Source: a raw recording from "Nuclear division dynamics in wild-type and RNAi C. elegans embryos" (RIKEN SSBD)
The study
A collection of 3D time-lapse DIC recordings of early C. elegans embryos, either wild type (N2) or with one gene silenced by RNAi, made to measure nuclear division dynamics.

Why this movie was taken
It is one recording of the collection, an embryo after RNAi of pars-1 (T20H4.3; by its name, a prolyl-tRNA synthetase gene, which the record does not state). Wild-type recordings in the same set serve for comparison. Nobody chose it for what it shows, so it may be uneventful. Imaging is label-free DIC: no fluorescent marker, and grey levels reflect optical relief, not a molecule. The six panels are six focal planes of the same embryo, 3.5 µm apart, in reading order, so a nucleus can pass from one panel to the next. Scale 0.158 µm per pixel. There are 180 frames, 40 s apart, from 0 to 119.3 min; time since fertilisation is not recorded and anterior is not marked. Each frame was shrunk and divided by its median brightness, so overall brightness changes over time are not informative. 27 frames are missing and appear black. RNAi delivery and strength of silencing are not stated.

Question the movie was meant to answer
When and where do nuclei divide in this pars-1(RNAi) embryo, and does the timing or arrangement of divisions differ from wild type?

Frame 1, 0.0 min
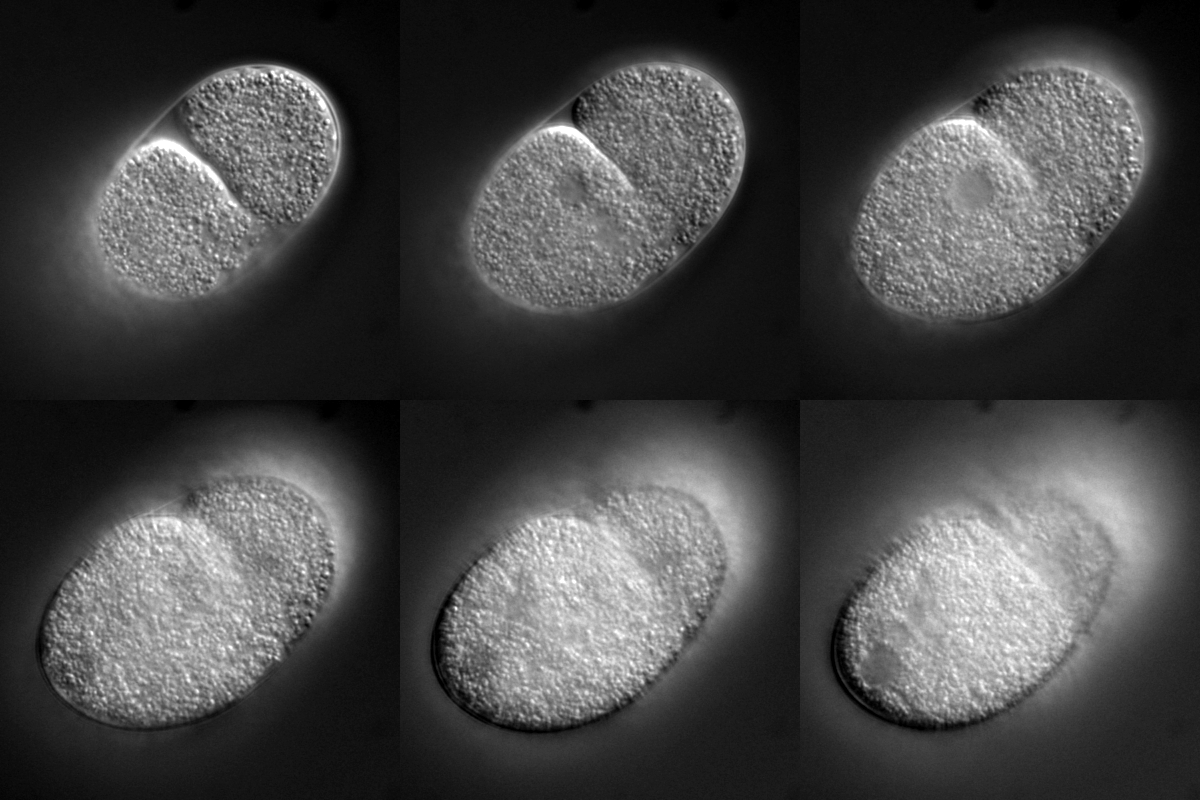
This is an early *C. elegans* embryo, probably a one-cell zygote with its two pronuclei still apart. Yolk granules roughen the cytoplasm under DIC, whereas nuclei exclude them and appear as smooth discs. One disc lies near the middle of the embryo, beside a deep indentation, and another lies against the far end of the larger lobe in the deepest plane. I read these as the oocyte pronucleus migrating and the sperm pronucleus at the presumptive posterior cortex. The indentation cuts deeply in the shallowest plane but is one-sided or faint deeper down, and the smaller lobe shows no clear nucleus, so it is probably the transient pseudocleavage furrow, made by anterior actomyosin contractility. A two-cell embryo is less likely, but only later frames can exclude it.

In wild type, the pronuclei meet, centre and rotate, and an off-centre spindle then yields a larger anterior AB and a smaller posterior P1. AB divides first, by about two minutes.

PARS-1 should charge tRNA with proline for translation. Silencing it could slow cycles that need newly made proteins such as cyclins, or harm the oocyte earlier, although maternal protein may mask the loss. The movie tests division timing and arrangement; nothing here yet shows a defect.

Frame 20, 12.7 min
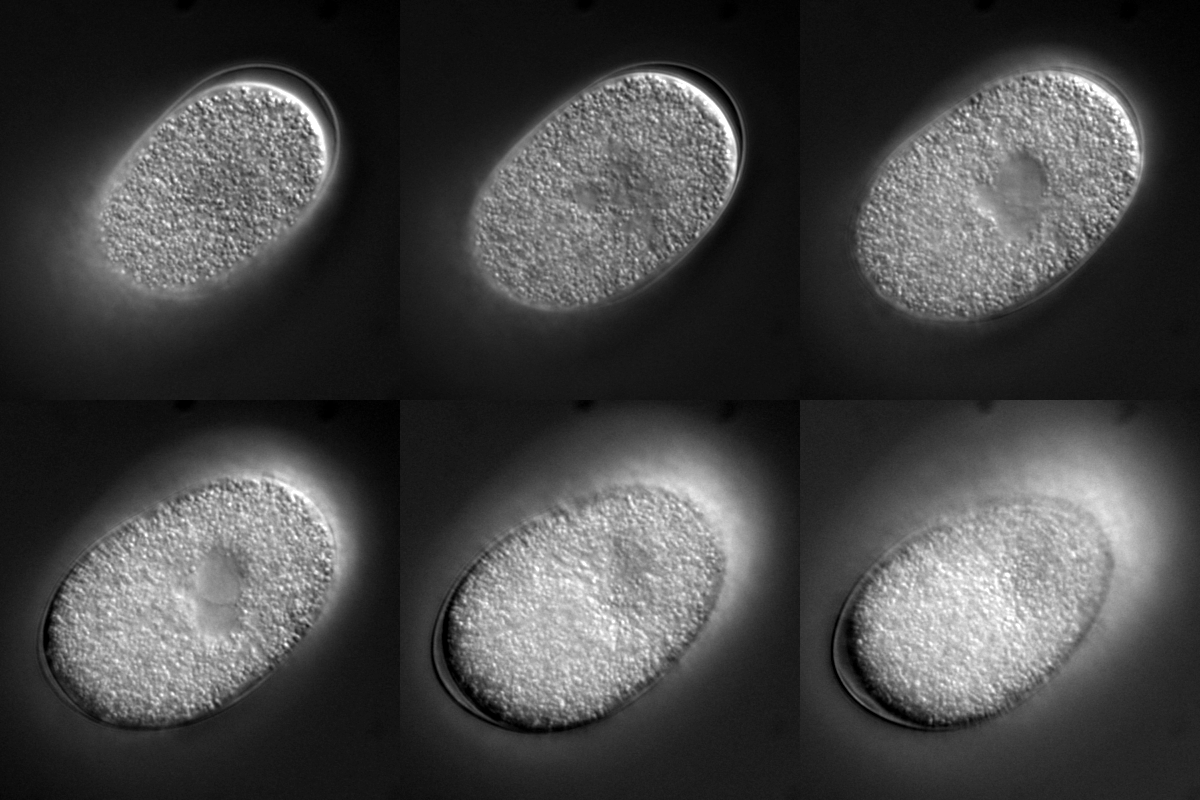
The embryo is confirmed as a single zygote, because its deep indentation relaxed without cutting through: it was shallow by 6.7 min and gone from the mid-planes by 8.7 min, as expected of a pseudocleavage furrow.

The sperm pronucleus left the posterior cortex while the oocyte pronucleus lingered near mid-embryo, then covered the remaining distance quickly between 6.7 and 8.7 min. In wild type such acceleration follows capture by sperm-aster microtubules, along which dynein pulls the nucleus. They meet in the posterior half, where a further smooth patch is probably a centrosomal region, though an extra nucleus is not excluded.

By 12.7 min the joined pair has moved to mid-embryo, slightly anterior, with a thin boundary still dividing it. That boundary lies oblique to the long axis, so rotation is probably incomplete. The cell has drawn away from the eggshell at both ends, perhaps from cortical tension rising toward mitosis. No spindle is visible, and the sequence looks like wild type so far.

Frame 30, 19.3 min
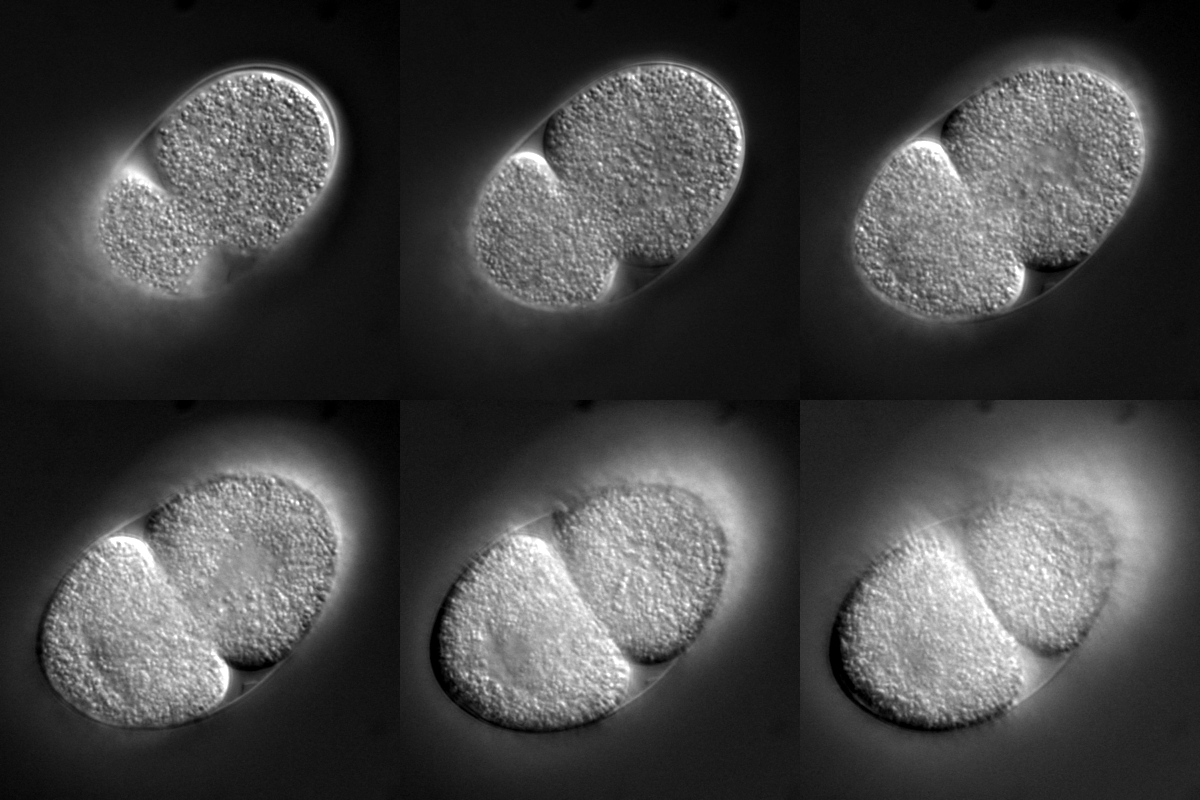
The zygote has gone through its first mitosis and is splitting in two. The boundary between the paired pronuclei is lost by 13.3 min and only a small smooth patch remains at 14.0, so their envelopes probably broke down soon after 12.7 min, letting microtubules reach the chromosomes. By 14.7 min granules line up in rays reaching toward the posterior cortex, as astral microtubules would arrange them. At 16.0 min a smooth patch lies well toward the posterior end, probably the posterior centrosome after spindle displacement; in wild type, cortical dynein pulls harder there.

The cortex is still smooth at 17.3 min, yet by 18.0 min the furrow indents both flanks, and by 19.3 min it cuts deep. In wild type, RhoA drives the actomyosin ring that does this. The daughters look separated in deeper planes but not clearly in shallower ones. The anterior AB is probably larger, although the embryo's tilt confuses the comparison. Neither daughter shows a sharp nucleus yet.

From the last distinct pronuclei to the furrow takes roughly five minutes, against about four in a wild-type recording of this set. At one image every 40 s that is a slight lengthening at most.

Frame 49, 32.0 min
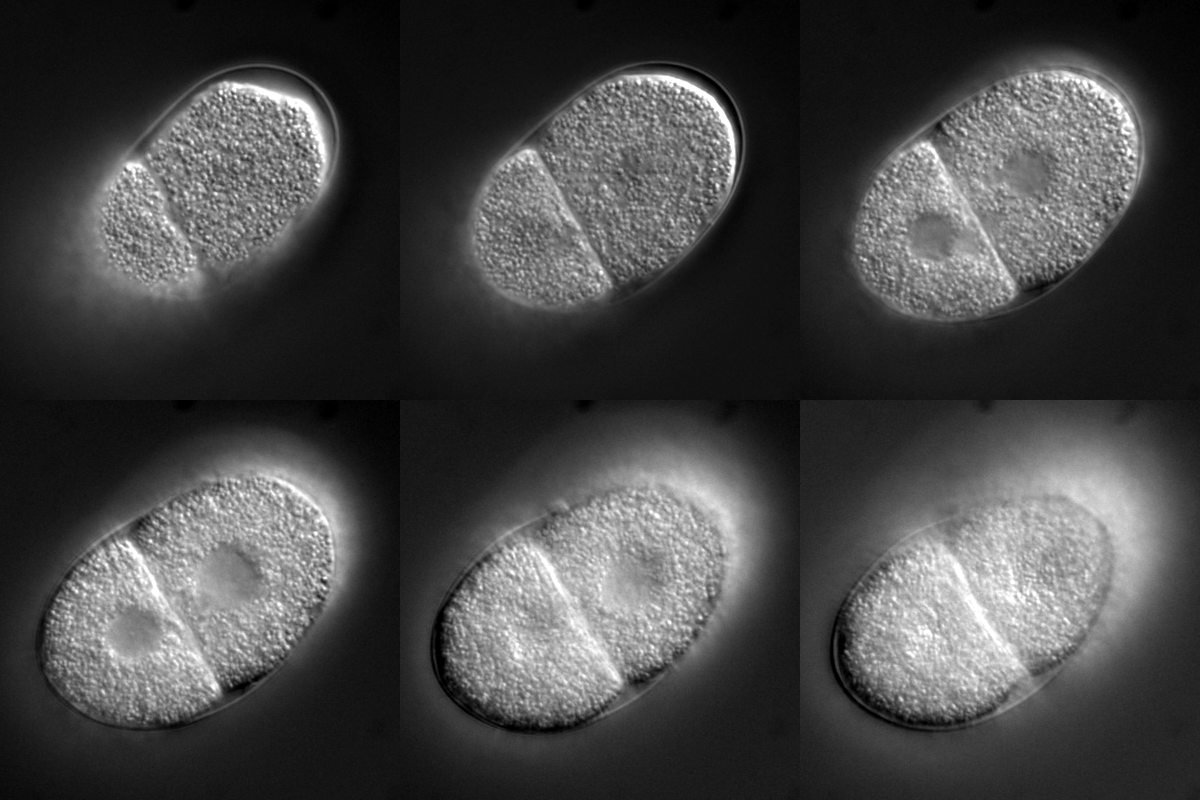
The embryo has entered two-cell interphase: AB and P1 have rebuilt their nuclei and settled against each other. Both cells stay rounded through 21.3 min, then close the clefts beside the furrow as cortical tension probably eases. Their boundary looks bent, and incomplete in deeper planes, at 23.3–25.3 min, but it is continuous and straighter by 28.0 min. It was therefore probably a tilted contact flattening out, though brief furrow weakness is not excluded.

AB's nucleus is faint at 23.3 min, and both nuclei are distinct by 25.3 min. They enlarge afterward, as expected when nuclear import follows envelope assembly. AB is now clearly the larger cell, with the larger nucleus. P1's nucleus has shifted to shallower planes and lies near the contact, with a smooth extension toward it that may be a centrosomal region; in wild type, dynein pulls this complex that way as it rotates.

About 14 minutes after furrow onset, neither nucleus has broken down. In two wild-type recordings of this set AB is already furrowing about 13–14 minutes after the first furrow. AB is therefore running late, although the sessions may have differed in temperature.

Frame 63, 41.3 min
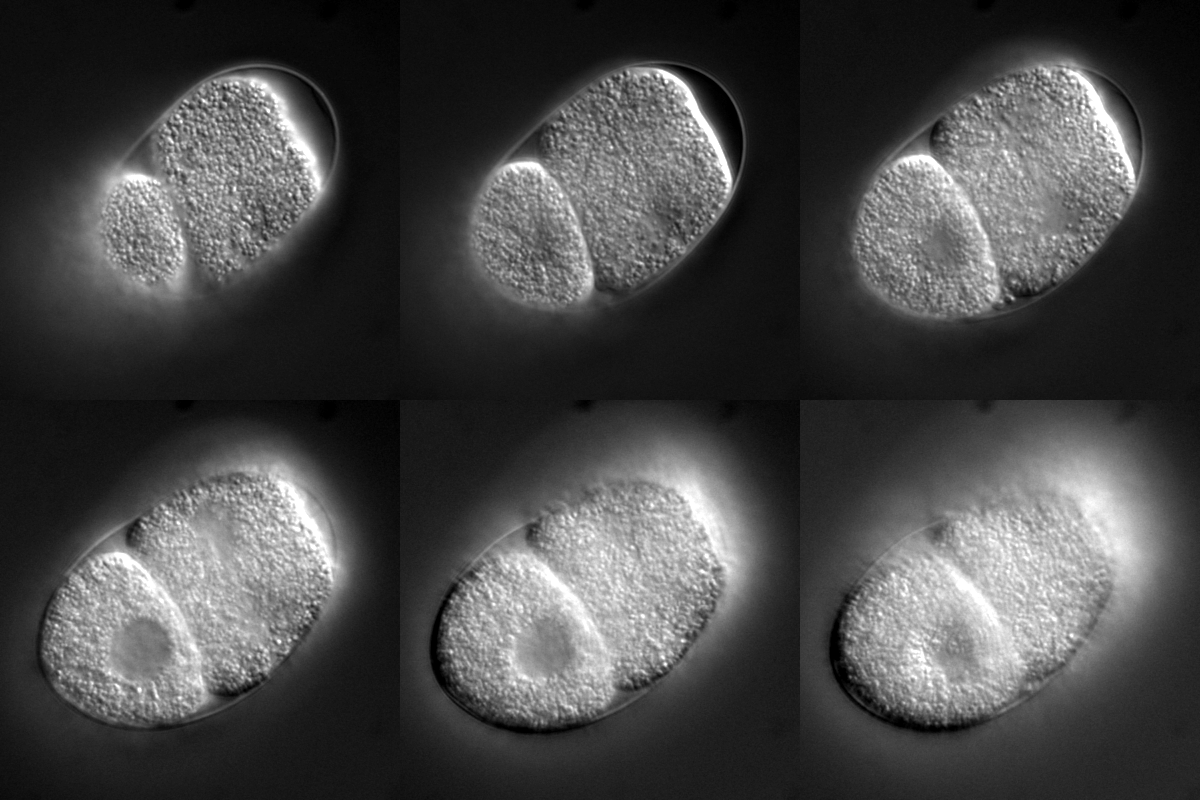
AB has entered mitosis and reached probable anaphase, while P1 still holds an intact nucleus. AB's nucleus moves anteriorly and into shallower planes by 35.3 min, blurs by 38.0 min, and by 40.0 min leaves only a small smooth patch with radiating granules, as expected after envelope breakdown and spindle assembly. At 41.3 min smooth areas lie near opposite flanks of AB, probably separated spindle poles. They mark a transverse, somewhat tilted division axis, as in wild type. AB has widened along it, and its flattened, faintly notched anterior face suggests early furrowing.

AB first rounds and bulges into P1; by 41.3 min P1 bulges into AB instead, probably as cortical tension shifts during AB's elongation. P1's nucleus now lies deeper, perhaps displaced by this reshaping.

AB reaches this stage about 23 minutes after the first furrow, against about 13–14 in two wild-type recordings of this set. Its mitosis, from the last sharp nucleus to the first notch, takes about four minutes against about three. Most of the added time therefore falls in interphase. Limited synthesis of mitotic regulators could do this, but the recordings give no temperature, so the cause is open.

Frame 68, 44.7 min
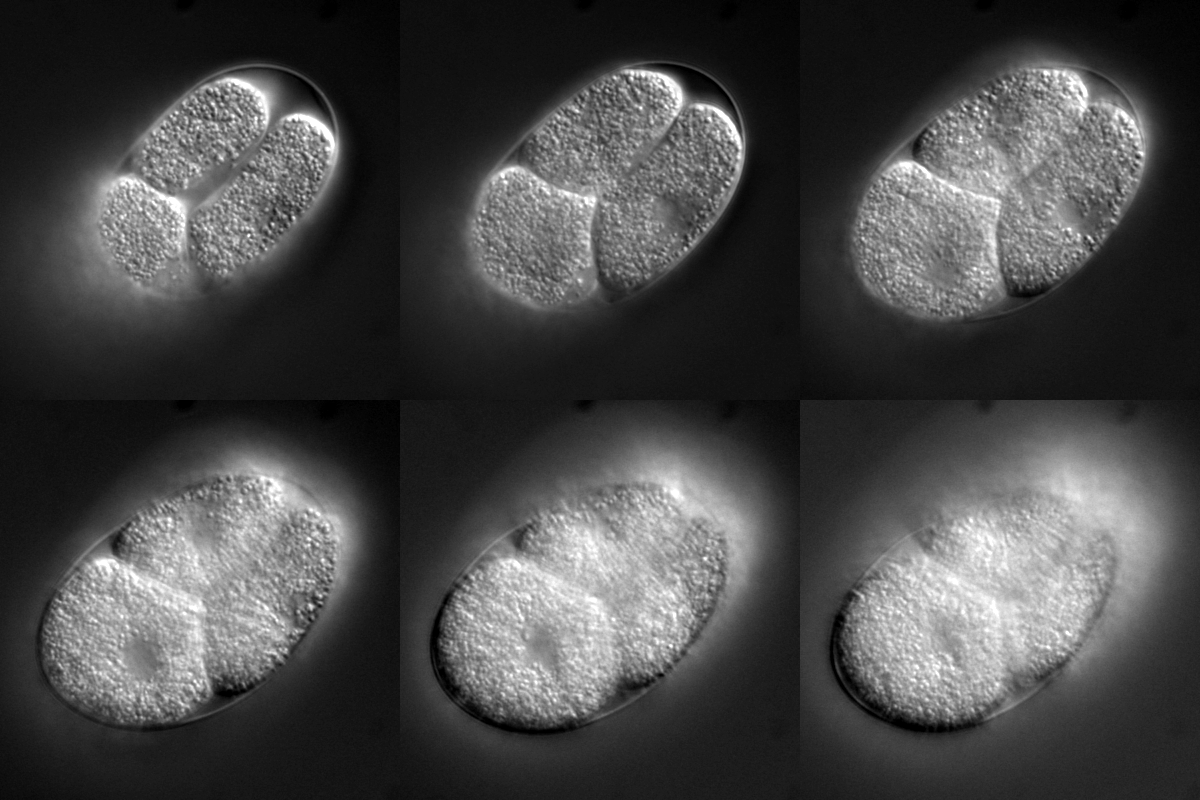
AB is completing cytokinesis while P1 approaches mitosis. AB's furrow cuts in from the free anterior face at 42.0 min, reaches both shallow and deep regions by 42.7 min, and separates the daughters in the shallowest plane by 43.3 min. A faint fibrous bridge still joins them at mid-depth, probably the compressed spindle midzone. Small smooth patches far apart in the daughters are probably centrosomes or re-forming nuclei.

The daughters now bulge into P1, drawing its anterior edge into a corner where the three cells meet. This reverses the earlier curvature, probably as the closing furrow pulls on the contact and the daughters round up.

P1's nucleus shrinks from a large disc to a small, irregular patch by 44.7 min, suggesting that its envelope is breaking down. That is about five minutes after AB's probable breakdown, longer than the lag of about two to three minutes in wild-type recordings of this set. Replication stress delays P1 more than AB in other work [PMC5058509], so a selectively slowed P1 is plausible, but cold would stretch the lag too.

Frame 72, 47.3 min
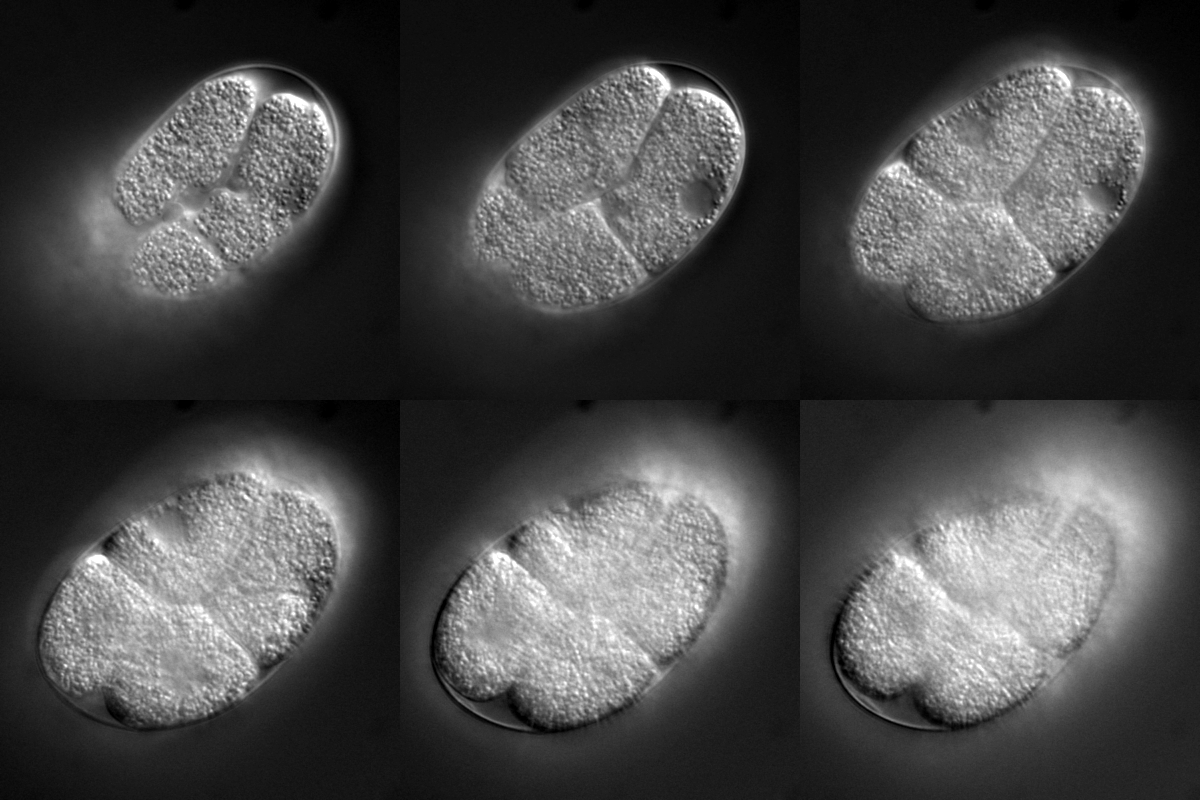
P1 has passed through mitosis and begun cytokinesis. Its shrunken nucleus gives way by 45.3 min to a blurred smooth band roughly parallel to the contact with AB's daughters, probably a forming spindle. The posterior face flattens at 46.7 min, and by 47.3 min a furrow cuts into it across several planes, about five minutes after AB's furrow. P1's slower start has therefore not become a slow mitosis.

The furrow enters close to the posterior pole, and the smooth regions in the two forming daughters lie on a line about 50° from the long axis in projection. P1 is thus dividing obliquely, with both forming daughters still facing AB's. Wild-type P1 normally divides closer to that axis. Its nucleus–centrosome complex may have rotated incompletely, or the spindle may have turned under crowding by AB's rounded daughters; the embryo's tilt makes the angle uncertain. The forming daughters look unequal.

AB's daughters are now separated by a continuous boundary at mid-depth. Smooth discs near their opposite outer flanks, clearest in one daughter, are probably re-forming nuclei.

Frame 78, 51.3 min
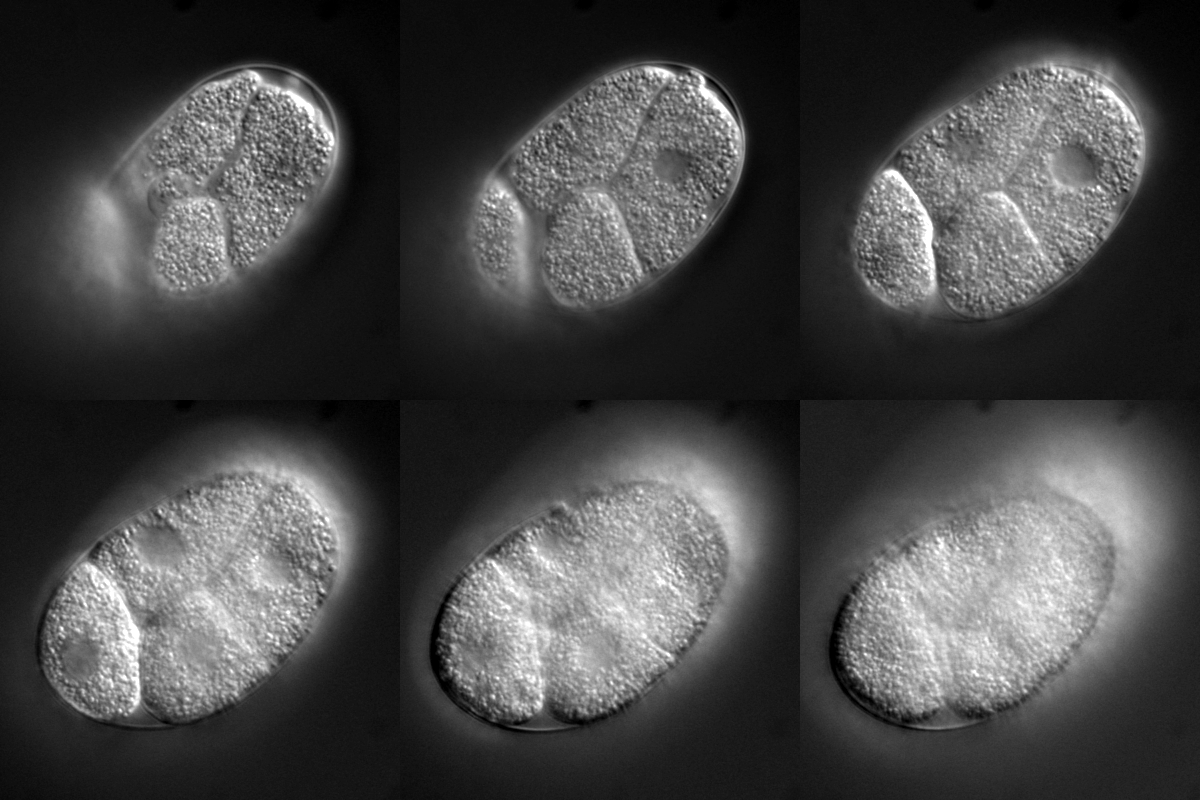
P1 has finished dividing, and the embryo now has four cells, each rebuilding a nucleus. P1's furrow is through by 49.3 min, leaving a smaller posterior cell, probably P2, and a larger one, probably EMS, whose domed front wedges between AB's daughters. The contacts flatten afterward and the posterior notch fills, as expected when cortical tension falls after mitosis.

P2 occupies the posterior end, touching EMS and only one AB daughter, provisionally ABp; EMS reaches the other, probably ABa. This is close to the wild-type rhombus, so P1's oblique division has not kept the cells from their usual neighbours, probably because the shell packs them together. In wild type, P2's contact with ABp allows Notch signalling.

ABa's nucleus enlarges and moves from the outer flank toward the cell centre, probably as microtubules recentre it; ABp's is also distinct. P2's and EMS's nuclei emerge later, clearest by 50.7–51.3 min, preserving the AB-before-P1 order. Any clear defect so far is in timing, not arrangement.

